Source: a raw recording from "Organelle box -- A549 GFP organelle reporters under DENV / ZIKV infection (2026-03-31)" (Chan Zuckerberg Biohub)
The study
Live A549 human lung adenocarcinoma cells, each well carrying one GFP-tagged organelle marker, were imaged in 3D every 6 h on a spinning-disk confocal, in two uninfected wells, a Dengue virus well and a Zika virus well. The collection allows organelles and cell shape to be compared across these conditions.

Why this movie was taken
It is one of nine Zika fields with this marker, all from well D5; fields may overlap and are not independent replicates. Nobody chose it for what it shows. Left: GFP-tagged CLTA, a marker for clathrin-coated vesicles, as a maximum projection that may not span the whole cell depth (gamma 0.7, fixed contrast, brightest parts can saturate). Right: label-free phase of the same field, one plane. Four frames, at 0, 6, 12 and 18 h after the first; filming began a few hours after virus was added, dose not given. 0.352 µm per pixel. No channel reports which cells are infected, and events between frames are unseen. Bleaching, drift and focus are uncorrected.

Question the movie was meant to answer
Do the distribution or brightness of the CLTA signal, and the cells' shape and number, change over 18 h in the Zika virus well, and does this differ from the uninfected wells?

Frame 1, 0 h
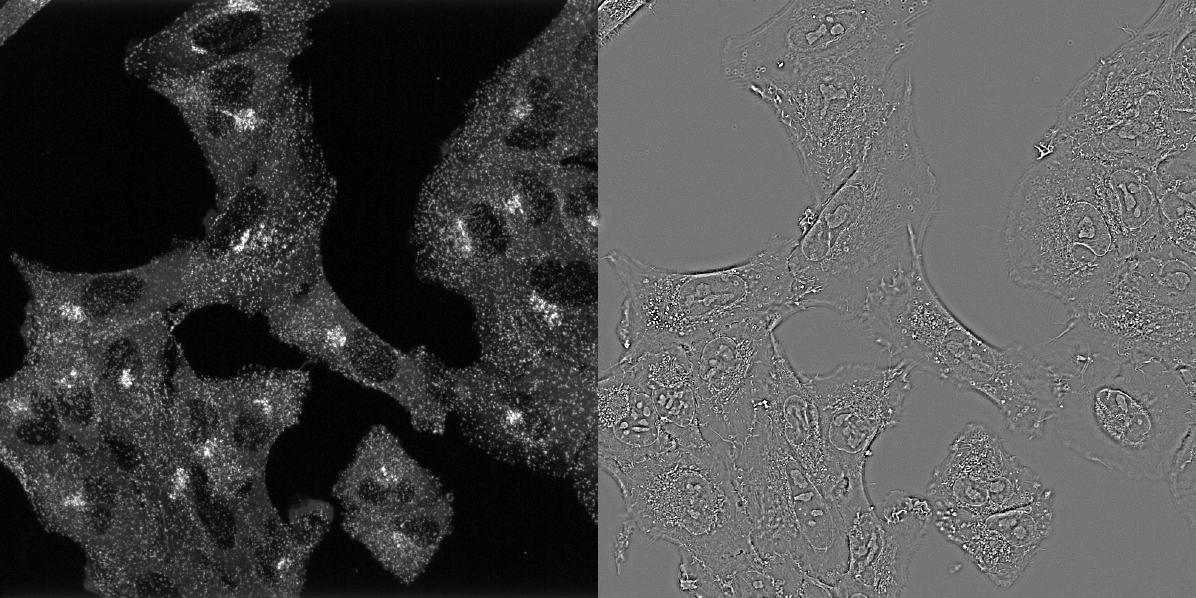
These A549 lung epithelial cells are running clathrin traffic at two main sites. Clathrin triskelia, each carrying light chains such as the tagged CLTA, are recruited from the cytosol by adaptors and assemble into coats that shape membrane into vesicles. At the plasma membrane these coats internalise receptors; at the trans-Golgi network and endosomes they sort cargo, including lysosomal enzymes. Here CLTA marks both: scattered puncta across each cell, probably mostly coated pits and vesicles with some endosomes, and a dense cluster beside most nuclei, where the Golgi and recycling endosomes normally sit. The haze between puncta fits unassembled cytosolic clathrin. It is excluded from nuclei, so the puncta over them probably lie on membrane above or below.

In other work, Zika virus enters many cells by clathrin-mediated endocytosis, then replicates on remodelled ER near the nucleus. Entry of the first virus may already be largely over, so this series mainly asks whether later infection disturbs clathrin organisation, cell shape or survival.

At this point the cells look healthy: flat, adherent, joined in islands with open substrate between, with clear nuclei and nucleoli in phase and little rounding. Nothing identifies infected cells, so this is an early post-exposure baseline, not an uninfected one.

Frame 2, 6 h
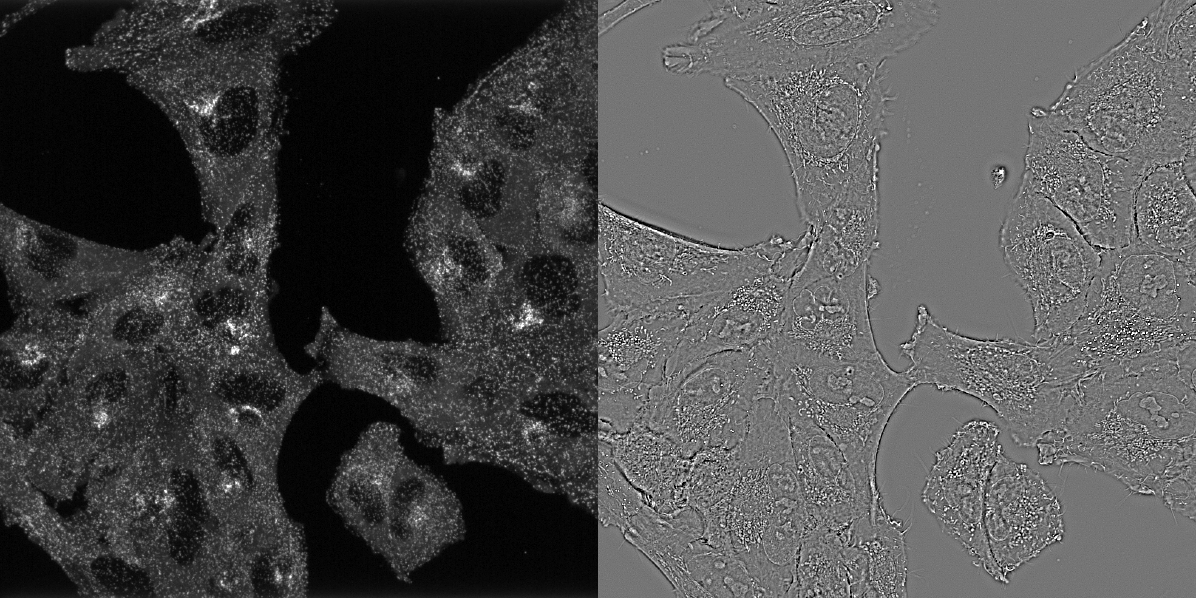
The cells are still crawling and rearranging their islands, so actin-driven motility and adhesion remain working. Cells of the left island have spread over the small opening they enclosed at 0 h, and the spindle-shaped cell bridging the two islands now meets the left one only at a narrow contact. The isolated pair stays attached, and no widespread rounding or loss is visible, although cells have moved too far to follow each one across 6 h.

Clathrin still assembles across the cells, with CLTA puncta dense throughout and nuclei clear of haze. The juxtanuclear clusters persist but hold less of the coat protein: strong compact clusters fall from about 25 to 16, and several look looser, notably in the pair and the right island. Cytosolic CLTA haze is unchanged, so bleaching alone is a poor explanation. Golgi and endosomes may be repositioning as cells move, though focus could contribute.

In one left-island cell CLTA arcs around a small rounded dark area just outside the nucleus. Phase shows granular, organelle-rich cytoplasm there and no separate nuclear outline, so a cytoplasmic compartment is more likely than a nuclear lobe. In other work Zika remodels ER into a compartment beside the nucleus (PMC8699624), but an endosomal vacuole would look similar, so this does not identify infection.

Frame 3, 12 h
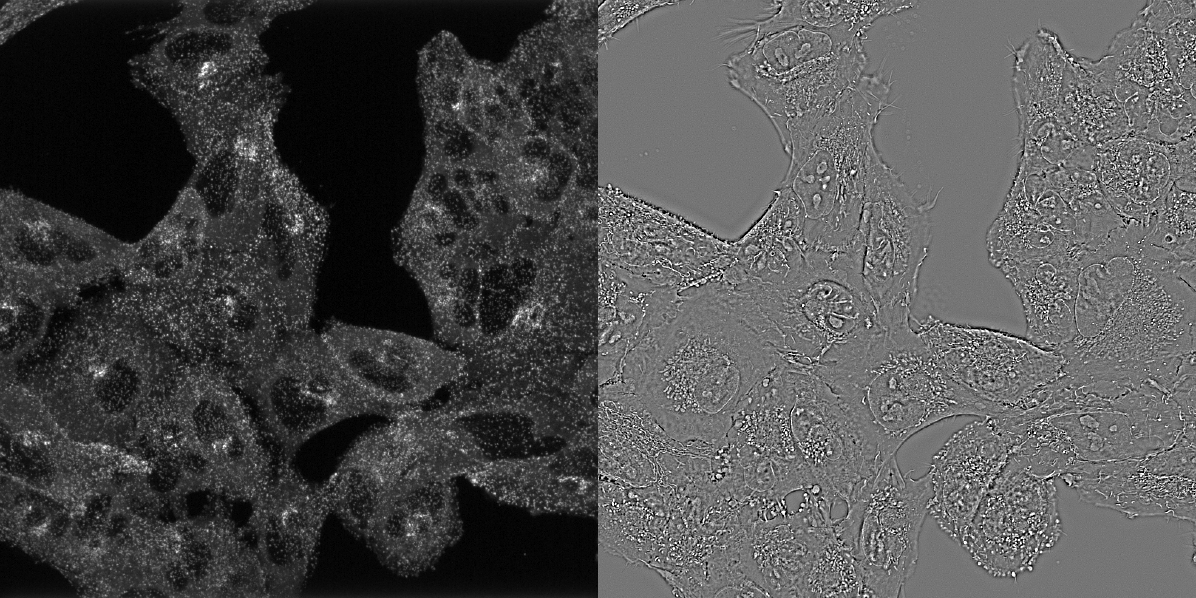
The islands are merging into one sheet, so the cells can still crawl, spread and make contacts at a time when Zika, if established, would be replicating. The narrow contact between the islands has become a broad cellular bridge, and the formerly isolated pair now abuts the sheet, leaving a small opening beside it. No widespread rounding or detachment is visible.

Clathrin coats still assemble throughout, as the dense CLTA puncta show, but many juxtanuclear clusters look smaller or dimmer than at 6 h, and the share of CLTA light they hold falls from about 7 to 5%. The cytosolic haze falls only about 3%, so bleaching alone does not explain this. Golgi and endosomal membranes may be dispersing, although focus could also lower their signal.

More cells now have irregular or multiple CLTA-poor areas near the nucleus, especially in the right island. Lobed areas also occur in uninfected cells, so they are not a sign of infection by themselves. In one bridge cell the CLTA-poor area bends around a central patch containing clathrin. In other work on infected astrocytoma cells, the nucleus becomes bean-shaped beside the Zika compartment, and the Golgi lies close to that compartment (PMC8699624). That is possible here, but lobed nuclei, vacuoles or overlapping cells could give the same pattern.

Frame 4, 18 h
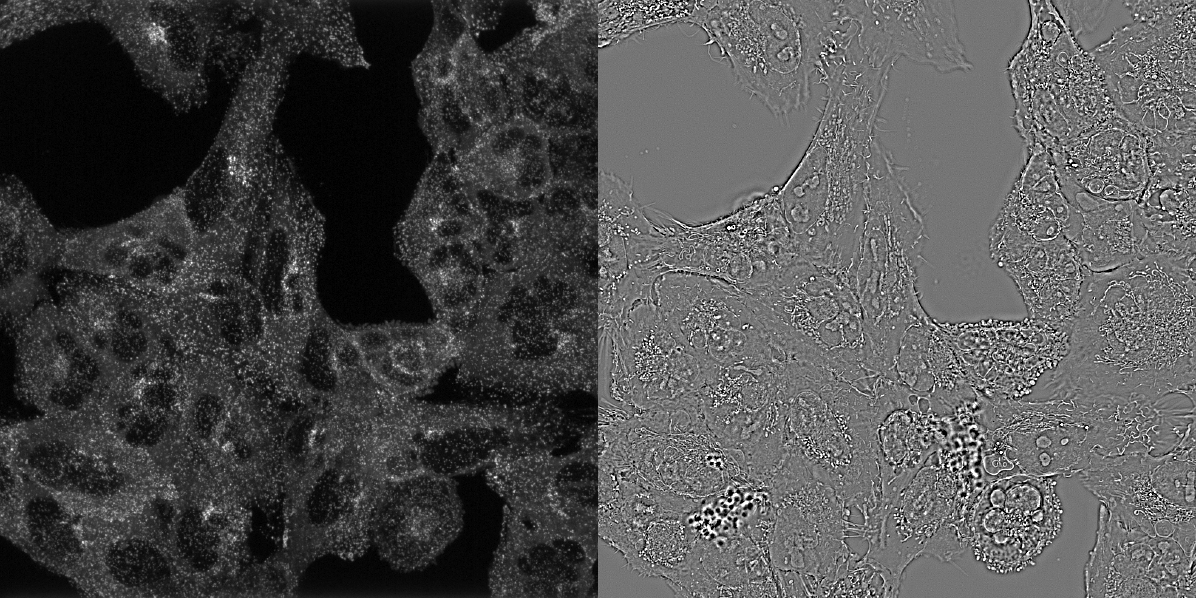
Signs of stress and probable local death now appear, although most cells remain spread and attached. One cell of the former pair has rounded, and several large, smooth-edged compartments not evident at 12 h ring a granular, CLTA-containing centre. In other work Zika can swell the ER into large vacuoles before death (PMC6971992), but endosomal vacuoles or a lobed or fragmented nucleus could look similar. The bridge cell, probably the one whose CLTA-poor area was bent at 12 h, is now packed with coarse refractile granules, has a beaded margin and carries a CLTA ring, so it may be stressed too. Two clusters of refractile granules, one beside the vacuolated cell and one over the left island, are probably fragments of dying cells; neither has a matching pattern of CLTA, and the granules could have drifted in.

Motility continues: cells have closed the small opening beside the pair, while the upper bridge has thinned to a stretched strand.

Clathrin coats still assemble, since CLTA puncta persist. Strong compact juxtanuclear clusters fall again, from about 13 to 7, while the cytosolic haze drops only about 5%. Uninfected fields keep most of their strong clusters at this time, so bleaching or crowding alone does not readily explain the loss. This fits Golgi and endosome rearrangement in the Zika well, but no channel shows that these cells are infected.

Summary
Clathrin triskelia shape coated vesicles at the plasma membrane, where receptors are taken in, and at the trans-Golgi network and endosomes, where cargo is sorted. At 0 h, CLTA marks both sites: puncta across each flat A549 cell and a bright juxtanuclear cluster in most. By 6 h the cells have crawled and closed a gap, and several clusters look looser or dimmer. By 12 h the two islands have merged through a broad bridge, fewer compact clusters remain, and many cells, especially in the right island, have lobed or multiple CLTA-poor areas near the nucleus. By 18 h one cell of the former pair is rounded and full of large compartments, a bridge cell is coarsely granular with a beaded margin, and two groups of refractile granules suggest local death, while most cells stay spread and the puncta persist. Coat assembly therefore seems to outlast the change in perinuclear organisation. Zika remodelling of ER near the nucleus could displace Golgi and endosomes, but no infected cell is identified.

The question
CLTA distribution changes, and the change differs from the uninfected fields compared. Strong compact clusters fall from about 25 to 16, 13 and 7, although the cells cover more of the field (53 to 67%); a second Zika field goes from 15 to 21, 18 and 12. Four uninfected fields, two per well, end with as many or more than they began (14 to 28 at 0 h, 22 to 31 at 18 h). The share of CLTA light in clusters falls from 10 to 4% here and from 10 to 5% in the second Zika field, but also falls by a quarter to under half without virus, so part of the fading is common to all wells. Overall brightness shows no clear Zika effect: the typical cell signal drops about 8% here and 10 to 17% in uninfected fields, and puncta density drops about 10% here and 10 to 16% there. Shape changes mainly through migration and spreading, which uninfected cells also show; large fields of coarse refractile granules appear by 18 h in both Zika fields and in none of the four uninfected ones, although single rounded or refractile cells occur there. Cell number shows no obvious collapse, but division and death cannot be counted at 6 h spacing. With one Zika well, a well effect cannot be separated from infection.

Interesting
1. CLTA-poor areas bend around a central clathrin patch in a bridge cell at 12 h, and CLTA forms a ring in what is probably the same cell at 18 h. In other work Zika builds a ring-shaped compartment beside a bean-shaped nucleus, with the Golgi close by (PMC8699624). Viral compartments may be corralling Golgi or endosomes; lobed nuclei or vacuoles are alternatives, and lobed CLTA-poor areas also occur in uninfected cells. Low confidence. Test: stain for Zika envelope protein, double-stranded RNA, ER, Golgi and DNA.

2. Strong juxtanuclear clusters are lost while peripheral puncta persist, and uninfected fields keep their clusters under the same imaging and similar crowding. Clathrin adaptors may be leaving a dispersing trans-Golgi network; in other cell types Zika gives a dispersed or expanded Golgi (PMC8648732) or one barely visible by electron microscopy (PMC8435300). Moderate confidence that the pattern differs from controls, low in the cause. Test: measure the cluster-to-puncta ratio per cell in unsaturated stacks from replicate wells, with AP-1, TGN46 and a viral antigen.

3. The vacuolated cell at 18 h lies close to one granule group. Virus-induced ER swelling and death are possible, as are endosomal vacuoles, a lobed nucleus or unrelated death. High confidence in the large compartments, low in their nature and cause. Test: frequent imaging with ER, endosome, DNA and death markers, plus a viral reporter.

